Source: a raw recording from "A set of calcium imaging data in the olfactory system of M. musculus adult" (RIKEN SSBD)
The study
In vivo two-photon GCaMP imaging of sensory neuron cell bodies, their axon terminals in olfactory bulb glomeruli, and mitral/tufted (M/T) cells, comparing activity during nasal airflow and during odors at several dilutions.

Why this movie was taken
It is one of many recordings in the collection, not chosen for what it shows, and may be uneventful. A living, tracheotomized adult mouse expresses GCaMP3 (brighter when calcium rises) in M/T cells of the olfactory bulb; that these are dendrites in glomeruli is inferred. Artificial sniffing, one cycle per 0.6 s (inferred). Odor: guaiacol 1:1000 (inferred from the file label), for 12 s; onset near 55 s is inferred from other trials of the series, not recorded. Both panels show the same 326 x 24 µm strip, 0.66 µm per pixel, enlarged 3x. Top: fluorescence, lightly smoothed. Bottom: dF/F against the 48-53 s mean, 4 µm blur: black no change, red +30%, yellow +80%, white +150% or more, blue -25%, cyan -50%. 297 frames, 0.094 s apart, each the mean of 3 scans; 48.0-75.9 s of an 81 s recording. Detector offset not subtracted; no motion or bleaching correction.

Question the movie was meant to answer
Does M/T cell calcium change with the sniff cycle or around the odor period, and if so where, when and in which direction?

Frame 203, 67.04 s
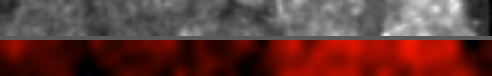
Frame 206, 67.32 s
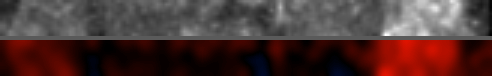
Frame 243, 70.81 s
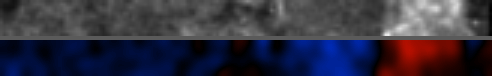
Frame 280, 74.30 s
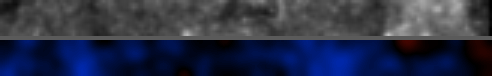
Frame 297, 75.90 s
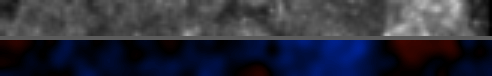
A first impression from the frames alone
The strongest guaiacol responder falls below its resting level after odor and almost loses its airflow rhythm for over 8 s. Seen: M/T dendrite signal drops from an odor floor of about 20% above the pre-odor mean to about 8-14% below it. It stays there, nearly flat, to the end, although both airflow-driven ends of the strip still pulse. The mottled neuropil also looks flatter than before odor. Known: GCaMP3 decay is far too fast to hold a deficit for seconds. Inference: the resting fluorescence included tonic or airflow-driven calcium, which is now removed by adapted sensory neurons or prolonged intraglomerular inhibition. A local blood-volume rise absorbing emission is a rival explanation for the dimming, but explains the lost rhythm less well.

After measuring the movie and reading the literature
Odor leaves its strongest glomerulus dim and quiet
After 12 seconds of guaiacol, the most strongly activated glomerulus in one imaged strip of a mouse olfactory bulb fell 17-21% below its resting brightness and lost about 70% of its sniff-driven pulsing for at least 7 seconds, in 4 of 4 trials, while two of the other parts of the strip kept most of theirs.

What could not be tested comes first. There is no calcium-insensitive channel, blank trial, other dilution or sensory-terminal movie, so calcium is inferred and the cause is untested. The counts are four trials of one glomerulus in one strip.

Before guaiacol, the glomerulus that will respond most strongly pulses with artificial sniffing, by 7-9% of its resting fluorescence at about 1.67 Hz. After 12 s of odor its signal falls with a time constant near 0.36 s, crosses the resting level within a second of the last odor peak, and settles on a flat floor 17-21% below rest in 4 of 4 trials, until the clip ends. The first reader saw the event correctly but understated its depth and the odor-period troughs. Sniff amplitude falls by 68-72% in 4 of 4. Two other regions show that the measurement can find a rhythm: the left end keeps 75-87% and the bright neighbour G2 69-97%.

Some results narrow the claim. Mid-left tissue loses 26-66% of its rhythm and the region at x 270-290 loses 56-64%. The deep dip belongs to this glomerulus; the rhythm loss is graded. The left end's small loss also allows a slightly weaker airflow after odor.

Is it calcium? The floor lies below most or all pre-odor frames. Fine texture falls by 45-49% and rhythm by about 70%, which one dimming factor would not give. Blurring strong enough to halve texture would strip neighbours to about 0.7, but they keep 0.86-0.97 or rise. A sub-micrometre lateral drift exists; correcting it changes nothing, and it reverses while the dip stays. A local tilt or a vascular part cannot be excluded. The lost texture follows plain brightness more than odor or sniff maps, which gives no extra support. Averaging, smoothing and gamma affect all regions alike; the excerpt hides recovery. Resting fluorescence is near its old value in the next opened trial.

Reduced sensory drive is slightly favoured: M/T suppression usually accompanies less glutamate (PMC8059884), and habituation is mainly peripheral (PMC4585128). Mechanical responses of sensory neurons use cAMP, but normal neurons recover swiftly (PMC7198493). Central inhibition and intrinsic adaptation remain nearly as likely. G2's afterdischarge fits poorly in time.

Suppression of odor-activated glomeruli after odor is in print (PMC13066794). What is left is the accompanying loss of airflow rhythm, not found in passages read. The likely source paper was not read and, judging by the file label, may plot this series. This is a repeatable new case of a known phenomenon.

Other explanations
1) Blood absorption (about 7%): no reference dye. One dimming factor would scale texture and rhythm equally; texture falls 45-49%, rhythm 68-72% (4 of 4). The mean falls only 17-21%, but added background light could explain that part alone. G2 next door is brighter and the dip stays flat for 7 s.
2) Focus shift (about 6%): lateral drift of 0.5-0.9 um is real, so some axial movement is possible. Blurring the pre image enough to halve texture (more than 2.5 px) would leave neighbours at 0.66-0.73, but they keep 0.86-0.97 and G2 rises. The drift reverses while the dip stays flat. A tilt affecting only G1 is not excluded. The slight texture loss at left and mid-left goes against perfectly stable focus.
3) Bleaching (<1%): F0 returns by the next opened trial. A slow decline of F0 across trials exists (G1 5%, G2 about 21%), too small per trial for G1.
4) Ongoing lateral inhibition from G2: G2 is +24 to +37% at 70-73 s and +1 to +17% at 73-76 s while G1 stays down. Poor match; slow inhibition remains possible.
5) Intrinsic M/T adaptation or afterhyperpolarisation: fits; not separable from reduced input here.
6) Airflow changed after odor: not a full stop, since left and G2 still pulse, but the left end falls to 75-87% of its former amplitude in 4 of 4 trials, so a small global reduction is possible; it is too small to explain 70%.

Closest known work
PMC13066794 (opened), nearest: Thy1-GCaMP6f M/T dendrites in glomeruli of awake mice, 5 s odors. Same: glomeruli that respond during odor are suppressed after it, others turn on after it, and the inverted pattern persists for seconds or longer. Differs: awake, population vectors; no sniff-resolved analysis or lost airflow rhythm in the passages read. Left as new: only the accompanying loss of the airflow rhythm in the odor-activated glomerulus.
PMC8059884 (opened): M/T suppression goes with reduced glutamate signal; suppression studied mainly during odor.
PMC4585128 (opened): 30 s odor lowers later odor responses of M/T glomeruli for minutes, peripheral origin; resting level and airflow rhythm not reported in passages read.
PMC7198493 (opened): sensory neurons' mechanical response depends on cAMP; silencing mostly when OMP is reduced or absent; not bulb imaging.
PMC13116878 (opened): basal glomerular calcium is partly endogenous and airflow-evoked sensory firing; 30 min odor gave no significant change in the basal map, which goes against a lasting effect of odor on resting level.
PMC5719977 (opened): mitral cells adapt to continuous odor; post-odor undershoot not described in passages read.

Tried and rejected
Bleaching, duplicated frames, saturation, display gamma and detector offset. Single-factor dimming, disfavoured because texture and rhythm fall by different fractions. Uniform defocus, disfavoured by the blur test. Lateral drift, corrected and effect unchanged. Ongoing lateral inhibition from G2, not matched in time. Withdrawn: my earlier claim that the whole change is bounded by G1; the dip is, the rhythm loss is not. Tests that gave no support: inside G1 the fractional loss does not track fractional odor response (r -0.13 to 0.17), and the loss map follows brightness (r 0.88-0.92) more than odor or sniff maps. First registration script failed and was rerun.

